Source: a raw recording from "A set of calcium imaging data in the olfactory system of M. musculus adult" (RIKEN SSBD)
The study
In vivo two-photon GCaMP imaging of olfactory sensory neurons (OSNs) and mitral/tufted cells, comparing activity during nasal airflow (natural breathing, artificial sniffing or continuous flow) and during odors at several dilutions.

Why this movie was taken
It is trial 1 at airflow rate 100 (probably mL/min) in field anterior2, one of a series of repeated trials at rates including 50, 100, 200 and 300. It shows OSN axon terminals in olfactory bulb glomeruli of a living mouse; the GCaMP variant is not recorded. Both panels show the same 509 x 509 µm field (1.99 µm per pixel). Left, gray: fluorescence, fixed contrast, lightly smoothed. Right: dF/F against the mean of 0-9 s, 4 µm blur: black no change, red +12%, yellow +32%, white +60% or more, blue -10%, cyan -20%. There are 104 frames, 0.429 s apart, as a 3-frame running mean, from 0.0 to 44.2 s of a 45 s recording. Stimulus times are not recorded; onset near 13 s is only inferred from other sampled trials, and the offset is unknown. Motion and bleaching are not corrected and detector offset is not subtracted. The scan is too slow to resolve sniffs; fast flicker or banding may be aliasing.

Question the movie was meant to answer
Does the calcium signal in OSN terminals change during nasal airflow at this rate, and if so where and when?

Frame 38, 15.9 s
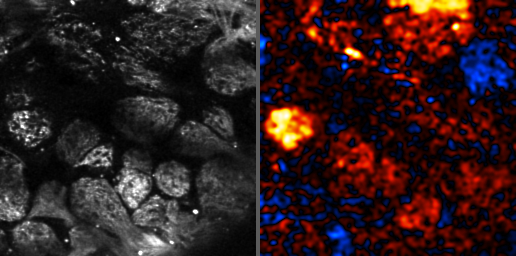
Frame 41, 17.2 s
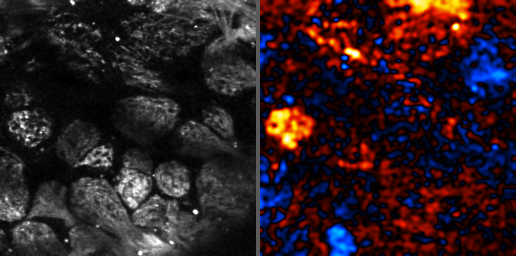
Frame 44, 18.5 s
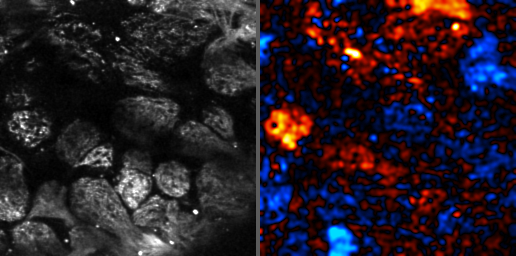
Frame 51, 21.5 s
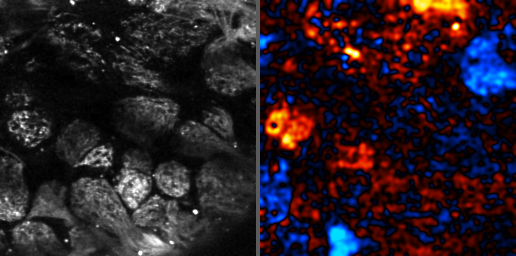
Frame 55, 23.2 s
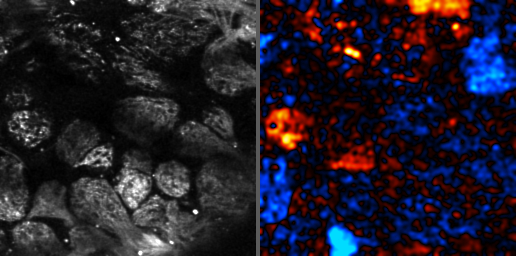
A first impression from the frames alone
Delayed, deep and reversible calcium decrease in one compartment during airflow. Seen: the compartment starts to fall about 2 s after the first rises, deepens over about 7 s to about -20%, keeps a sharp border, then recovers over 24-30 s as the rises end. The notes record the same fall and delay in the repeat trials. Established: glomerulus-generated GABA-B inhibition of sensory axons is reported to be largely intraglomerular, yet no rise precedes the fall here. Inference: continuous flow may remove breathing-driven or spontaneous tonic input from a receptor channel with a high resting rate, or the channel may be inhibited laterally. A delay of 2 s and slow deepening also fit blood-volume absorption above the compartment, which would make it an optical fall. Each possibility is worth separating, because suppression of sensory terminals by plain airflow would mean that airflow is coded in both directions.

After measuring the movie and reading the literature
Airflow lowers resting signal in one glomerulus
When air is blown through a mouse's nose, the nerve endings in one smell-processing compartment dimmed below their resting level in all six recordings checked, most in the one recording at the strongest flow, while some other compartments brightened; why it dims was not tested.

What could not be tested comes first. There is no calcium-insensitive channel, vessel map, drug, breathing or flow trace, or zero-flow control, so the cause is inferred.

What is seen is firm. A dim glomerulus at the lower edge of the field loses 23-28% of its fluorescence at flow 50, 100 and 200, and 47% in the single trial at 300. This holds in 6 of 6 movies, with the region drawn each time from the other movies, and it is the most negative of 18 glomerular regions in all six. The separate colour panel shows the same. All six movies are one field, apparently one animal.

Ordinary artefacts fit poorly. A one-pixel shift changes the region by at most 3%, the frame moves by at most 0.15 px in the rate-100 trials, and a ring just outside changes by +1 to -4%. The edge follows the glomerulus and its texture remains, though less well at 300 (r 0.90). Smoothing over three frames and fixed contrast cannot make a ten-second fall. Part may still be optical: the median glomerulus also dips 1-6% at 50-200.

The first reader's account needs three corrections. The fall has a time constant of 1.3-2.7 s and is near its floor by 18-19 s. It begins 1-2 s after the first rise at 50-200, but only about 0.6 s after it at 300. And it is not unique: a left-edge glomerulus falls 15-37% in 6 of 6 movies, starting earlier. An early rise is excluded only down to about 6%.

The best reading, about 80%, is a fall of resting calcium in the sensory terminals of a channel that is active at rest. Unequal resting activity that depends partly on airflow is established in awake mice (PMC13116878). Imposed flow might remove ongoing drive in the nose, inhibit the receptor neurons, or recruit presynaptic inhibition in the bulb. Against simple surround inhibition, two adjacent glomeruli stay within about 6% of baseline, depth is flat from 50 to 200, and at rate 100 the nearest strong riser is 171 um away. For it, risers come within 52-73 um at the other rates. These are not separated.

The source is very probably Iwata et al. 2017, which could not be read; it may plot this glomerulus. Odour-driven decreases in sensory terminals (PMC7335155) and clean-air suppression in tufted cells (PMC6597857) are known. What is left as new is a sustained decrease in sensory terminals during plain airflow, in 2 of 18 regions of one field. Wu 2017 and Inagaki 2020 were not readable, so this is not a claim of first report.

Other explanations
1. Presynaptic inhibition in the bulb (GABA-B or D2) by activated glomeruli, about 30% overall. For: starts after the rises; deepest at 300 when most tiles rise; strong risers come as near as 73 um (50), 67 um (200) and 52 um (300). Against: at rate 100 the nearest is 171 um; depth is the same at 50, 100 and 200; the adjacent elongated and wedge glomeruli stay within about 6% of baseline in 6 of 6. Not tested with blockers.
2. Blood-volume absorption or vessel shadow, about 5%. For: 1-2 s delay; a small field-wide fall at 50-200. Against: sharp glomerular border, ring outside nearly unchanged, a loss of half the light at 300. No vessel map.
3. Focus or brain movement, about 5%. For: edge position; 300 shifts by about 0.5 px in x; texture r 0.90 there. Against: neighbours stable, in-plane drift effect <=3% per pixel, same depth despite registration offsets from -1.6 to +0.8 px. No Z-stack.
4. Residual odour acting as inverse agonist, or dry or cool air: not testable; a peripheral mechanism, about 15%.
5. pH effect on GCaMP: not tested, about 3%.

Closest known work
Nearest opened: PMC13116878 (passages). Awake-mouse glomeruli have stable, unequal basal calcium, partly airflow-driven; plugging a nostril lowers it; odorants can give graded decreases. Same: high resting signal that can go down. Differs: plugging or odours, not imposed flow. Left as new: a sustained decrease in sensory terminals during imposed plain airflow, in 2 glomeruli of one field.
PMC7335155 (passages): inhibitory odour responses in OSN terminals of freely breathing mice. Differs: odours.
PMC6597857 (passages): some superficial tufted cells suppressed by inhaled clean air. Differs: postsynaptic, phasic.
PMC12506969 (passages): airflow discrimination; no terminal decrease in passages seen.
PMC3027679 (passages): flow rate in rat bulb, fields and mitral/tufted units.
Not opened: Inagaki 2020 Cell Reports 'Widespread inhibition...' (citation only); Wu 2017 PMC6596515, PMC4299233 and PMC7443284 (opening failed). These are not excluded.

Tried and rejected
- Processing: the 3-frame running mean spreads an event over about +-0.43 s, so it cannot make a 10 s fall, but it blurs onset times. The fixed-contrast gray panel has no zero-clipped pixels in the region and the separate colour panel agrees, so display scaling did not make it. Unsubtracted detector offset would make the true percentage larger, not smaller (inference). This is a single scan plane, not a projection (from the metadata, inference).
- Circular region choice: removed by drawing it from the other five movies; result unchanged.
- Field-wide drift (-1 to -5% at 50-100, +9% at 300) is too small or of the wrong sign.
- Single-compartment claim rejected: left-edge glomerulus in 6 of 6.
- '7 s deepening' replaced by tau 1.3-2.7 s.
- Upper-right glomerulus rejected as the same phenomenon: -5 to -17% at 50-200, +4% at 300, and a rise after flow in 100_2, 100_3 and 50_3.
- Positive control: the same measure finds the known upper-left rise in 6 of 6, +10 to +106%.

